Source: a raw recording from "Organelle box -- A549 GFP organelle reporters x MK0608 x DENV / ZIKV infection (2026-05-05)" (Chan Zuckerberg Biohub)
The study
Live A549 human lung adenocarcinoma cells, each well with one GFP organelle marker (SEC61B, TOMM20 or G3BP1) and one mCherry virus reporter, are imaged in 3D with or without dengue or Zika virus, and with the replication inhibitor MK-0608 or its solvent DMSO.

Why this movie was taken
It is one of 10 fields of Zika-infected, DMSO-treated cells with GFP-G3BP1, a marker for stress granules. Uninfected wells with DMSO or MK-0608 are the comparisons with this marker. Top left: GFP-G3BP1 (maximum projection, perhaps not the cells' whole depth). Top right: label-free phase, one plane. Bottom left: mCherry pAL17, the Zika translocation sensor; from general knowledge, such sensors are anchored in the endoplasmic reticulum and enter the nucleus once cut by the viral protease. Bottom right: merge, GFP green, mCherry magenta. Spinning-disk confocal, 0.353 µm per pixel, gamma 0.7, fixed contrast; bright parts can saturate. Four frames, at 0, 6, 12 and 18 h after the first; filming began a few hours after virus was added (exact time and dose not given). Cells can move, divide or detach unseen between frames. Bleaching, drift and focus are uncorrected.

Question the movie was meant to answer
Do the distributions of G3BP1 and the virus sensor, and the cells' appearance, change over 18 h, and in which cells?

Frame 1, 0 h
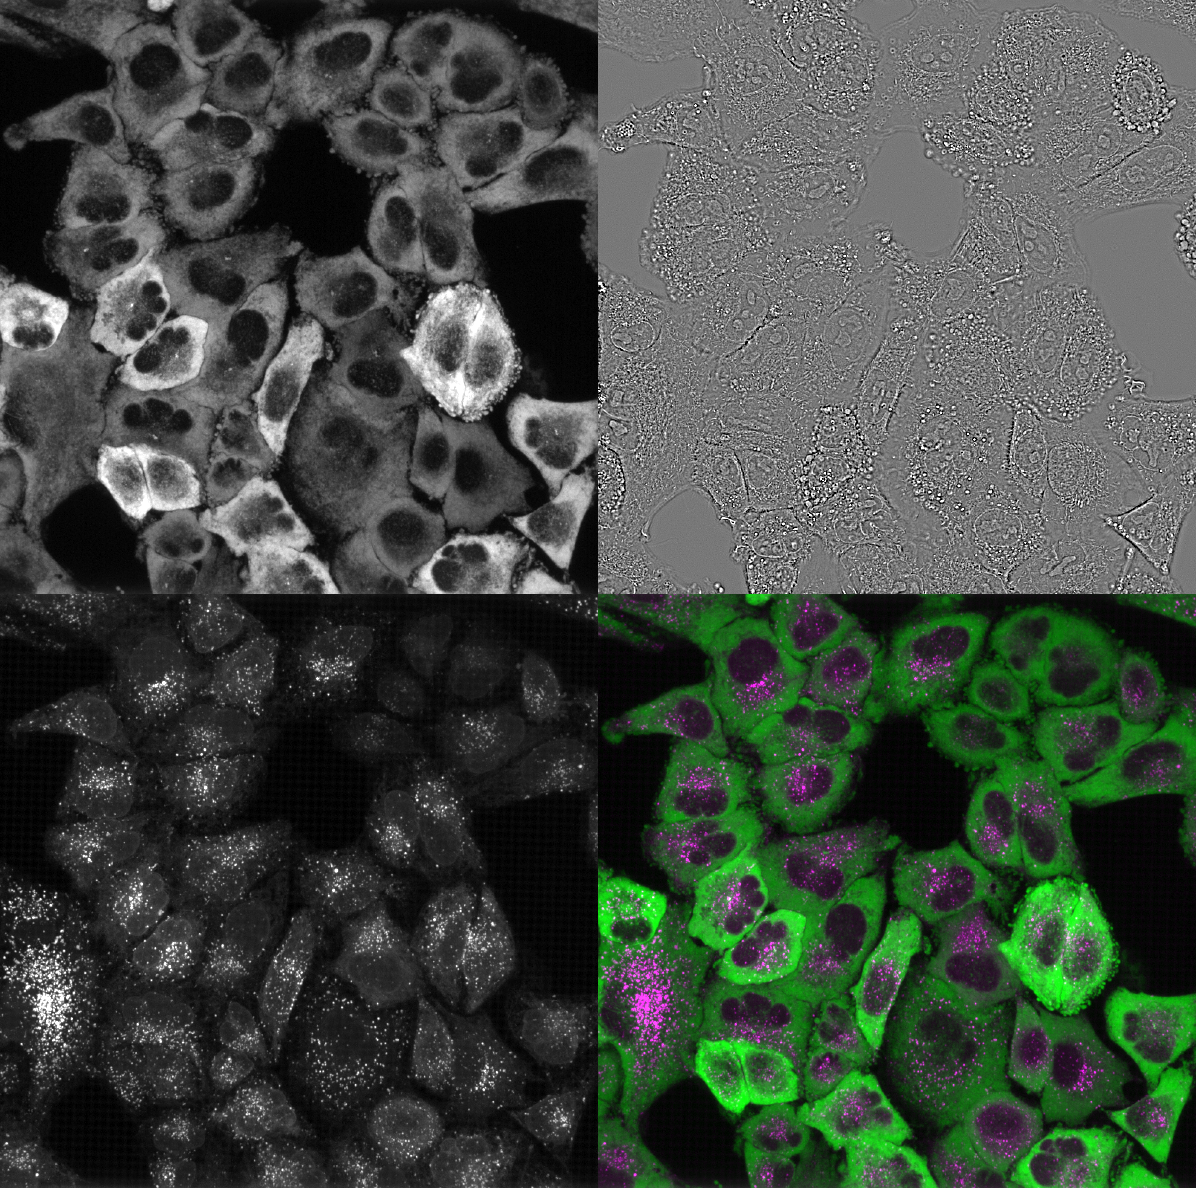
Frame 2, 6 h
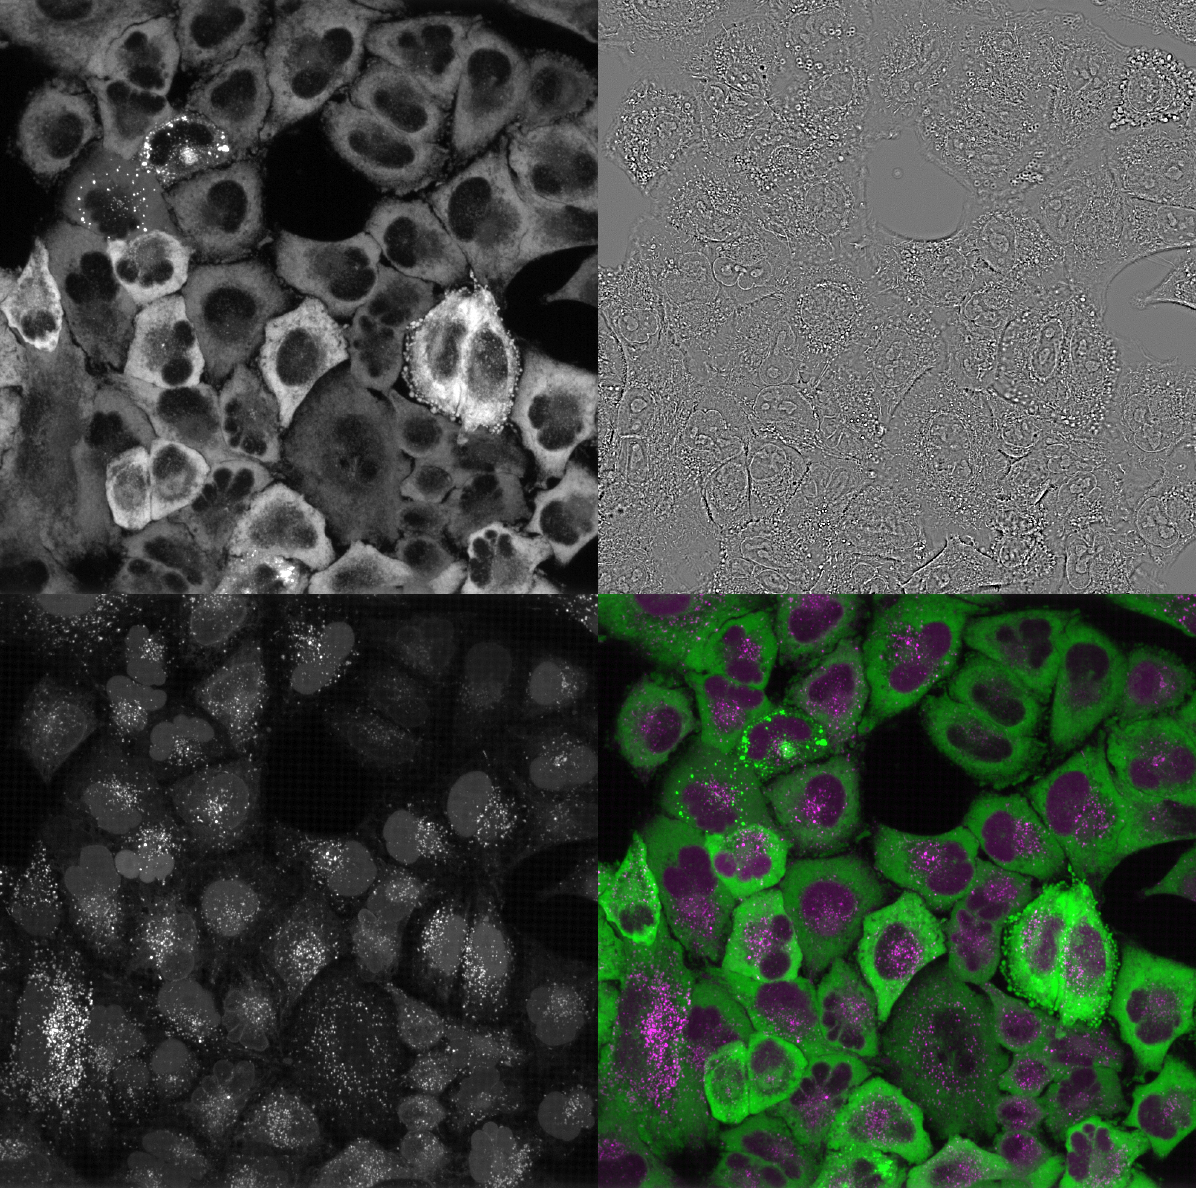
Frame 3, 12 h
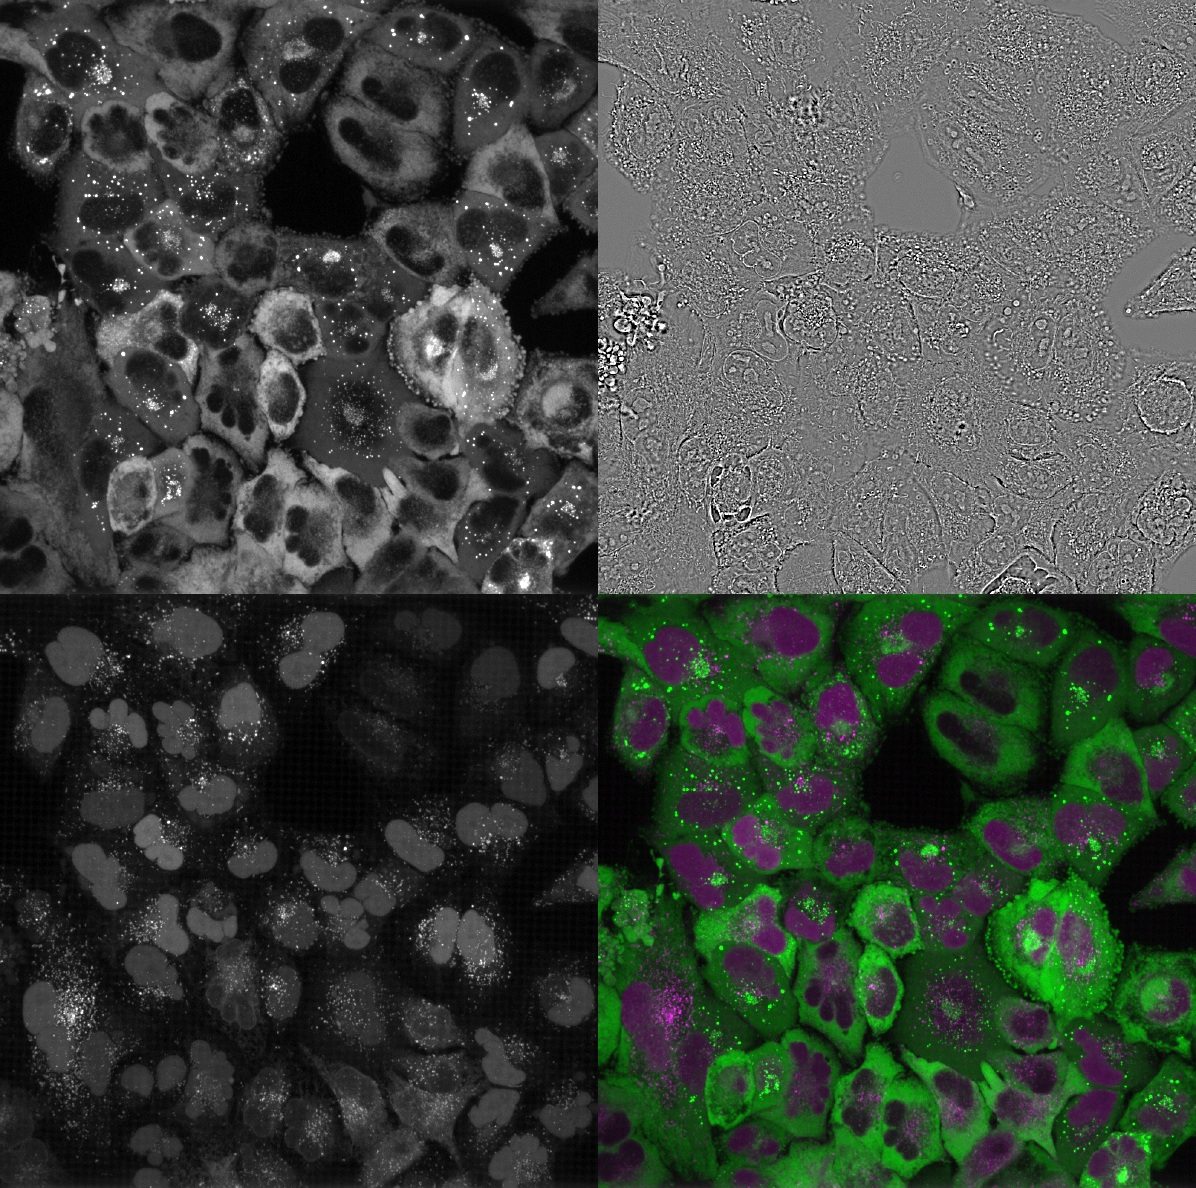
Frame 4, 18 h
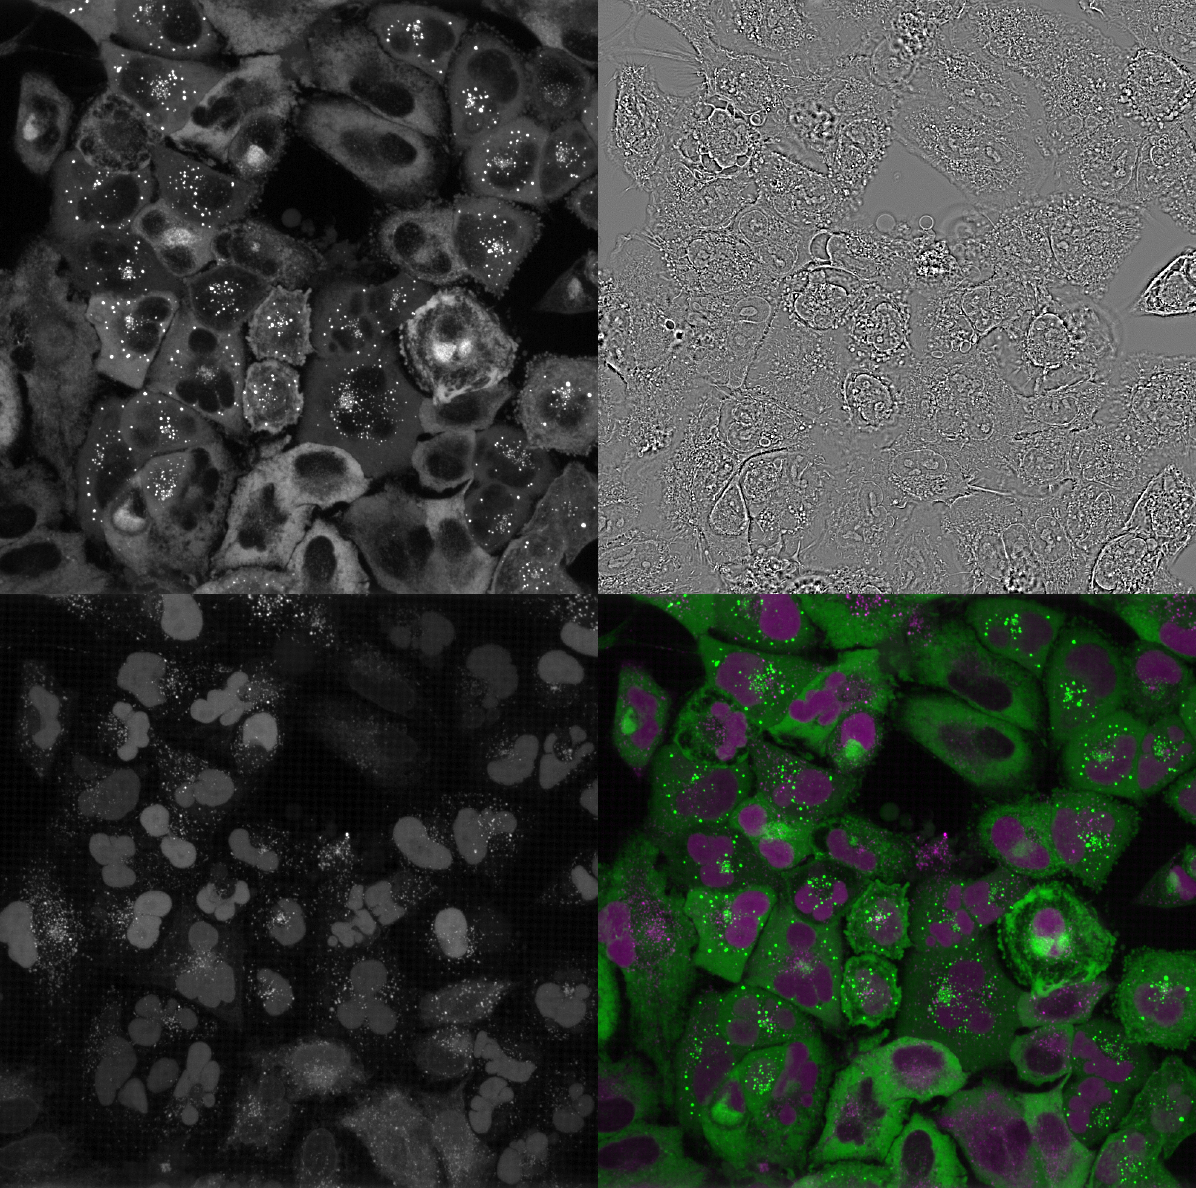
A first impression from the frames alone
A halo of very fine perinuclear G3BP1 foci becomes fewer, coarser foci beside the nuclei. At 12 h this cell carries many tiny foci, densest around the nuclei and thinning outward, unlike the larger scattered foci of its neighbours. At 18 h it has a brighter, coarser cluster beside the nuclei and fewer fine specks. This fits condensates that nucleate near the perinuclear ER, where viral RNA is made, and then fuse, ripen or are carried inward. The large cytoplasm and low G3BP1 level make it a natural test of whether foci start near the replication site. The six-hour gap hides the mechanism.

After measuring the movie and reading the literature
Infected giant cell's granules brighten beside the nucleus
In one very large Zika-infected cell, about 150 tiny G3BP1 granules around the nucleus become about 116 brighter ones six hours later; granules also brighten in 22 of 28 other infected cells checked in one well, and the cause is untested.

No test of mechanism was possible: single foci cannot be followed across six hours, and viral RNA, ER and RNase L were not marked. The test of age came out mixed. What follows is therefore mainly description.

The giant, dim cell is real. At 0 and 6 h its G3BP1 is smooth; at 12 h the Zika sensor is nuclear and about 150 fine G3BP1 foci surround and overlie the nucleus. At 18 h about 116 remain, and foci of high intensity have risen from 7 to 21. Isolated foci do not widen, so 'coarser' should read 'brighter'. The fall in number depends on the threshold and is small for bright foci (97 to 91). The cluster was already present at 12 h as a fine patch and becomes brighter and grainier while the nucleus takes on lobes.

The brightening is shared by 22 of 28 other infected cells matched by hand in one well, 22 of which also lose foci. Six do not brighten. Cells that first show foci at 18 h have fainter foci than older responders when pooled (p = 0.003), but the two groups come mostly from different fields; taken by field, the difference is clear in one and not in the other. Ageing of the foci is the likeliest account, not an established one. In this cell focus light rises and diffuse signal falls, as uptake would give, but total G3BP1 falls more than the foci gain, and over all cells the summed light does not rise reliably (p = 0.12).

The link to viral replication sites is not supported. At 12 h foci thin out from the nucleus just as sensor puncta do, so thickness or crowding is enough. At 18 h the foci keep their spread (9.6 to 9.5 µm) while the puncta spread outward. Dissolution with re-formation remains open. The maximum projection may hide overlaps or miss depth; unchanged spot width argues against a focus change but does not exclude it.

The kind is known. A549 cells make small, spherical, mutually fusing G3BP1 bodies when RNase L is active (PMC7008361), and such bodies are reported in Zika infection (PMC11234502). Chemical granules start small and coalesce near the nucleus (PMC3216988). Left as new is a modest brightening from 12 to 18 h in Zika-infected cells. Minute-scale filming with a viral RNA marker and an RNase L knockout would separate growth, fusion and replacement.

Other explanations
1. Fine foci dissolve and coarse ones form anew (about 25%). For: 6 h gap, faint class falls. Against: a cluster is present at both times beside or over the nucleus; this does not exclude turnover of its foci.
2. The perinuclear gradient follows thickness or organelle crowding. Supported at 12 h by the sensor puncta; this meets one of the finding's own refuting conditions for replication-site nucleation, though it does not touch the brightening. Thickness itself was not measured.
3. Inward carriage as the main process (about 10%). Against: spread 9.6 -> 9.5 µm here and far foci 11% -> 8%. For: in 29 cells median spread falls by 9% (ratio 0.91, p = 0.02, 23 of 29 not rising).
4. Focus, depth or projection change (about 10%). For: one projection, depth uncorrected; the age test that would exclude a frame-wide cause holds in 1 of 2 fields. Against: spot width unchanged, 6 of 28 cells do not brighten in the same frames. Bleaching would dim foci, and bleed-through was not found.
5. Low G3BP1 or large volume gives fine foci. Untested; 22 of 28 others are at least as bright in diffuse signal at 12 h, and some equally dim cells have brighter foci.

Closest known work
Nearest: PMC7008361 (passages opened): RLBs in A549 and U-2 OS after poly(I:C), live-imaged; small, spherical, G3BP1-positive, fusing with one another. Same: cell line, small foci, fusion as a route to coarser foci. Differs: dsRNA, not Zika. Left as new: only the brightening of foci between 12 and 18 h in Zika-infected cells (22 of 28 others), a modest addition.
PMC11234502 (review, passages opened): RLBs in flavivirus infections and holding sfRNA, including Zika; full-length genomes generally avoid stress granules. No ageing of foci in the passages read; speaks against condensation on genomic RNA.
PMC10830107 (passages opened): A549 make RLBs rather than stress granules after dsRNA; Zika RNA can condense with G3BP1 when translation is limited.
PMC6613768 (passages opened): fixed Zika-infected Huh7 cells; G3BP1 colocalises with dsRNA, TIA-1 foci in about 10% of cells. Supports G3BP1 near replication sites; no time course in the passages read.
PMC10754076 (passages opened): Zika replication compartments grow, merge, converge by the nucleus and become fewer, without microtubules or actin. Same sequence, but ER compartments.
PMC3216988 (passages opened): chemical stress granules start small and coalesce near the nucleus along microtubules, HeLa. Same sequence, other stress.

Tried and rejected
Nucleation at the nucleus from the distance profile: rejected as evidence, sensor puncta match. Larger foci: width unchanged. Bulk inward movement: spread unchanged. Bleed-through: none found. Age test pooled over fields: significant, but confounded with field and clear in only 1 of 2 fields. Uptake in all cells: summed light p = 0.12. Similarity of new 18 h cells to old cells at 12 h (p = 0.15) is a lack of difference, not proof of likeness. Cell B, the one matched cell with foci at 6 h: 0.52 -> 1.16 -> 1.12, with its ten brightest falling 4.5 -> 3.0 from 12 to 18 h, so brightening does not continue there. Unfiltered focus counts include cell edges; dim-background counts were used (infected main 72, 122, 698, 670; uninfected 28-54).

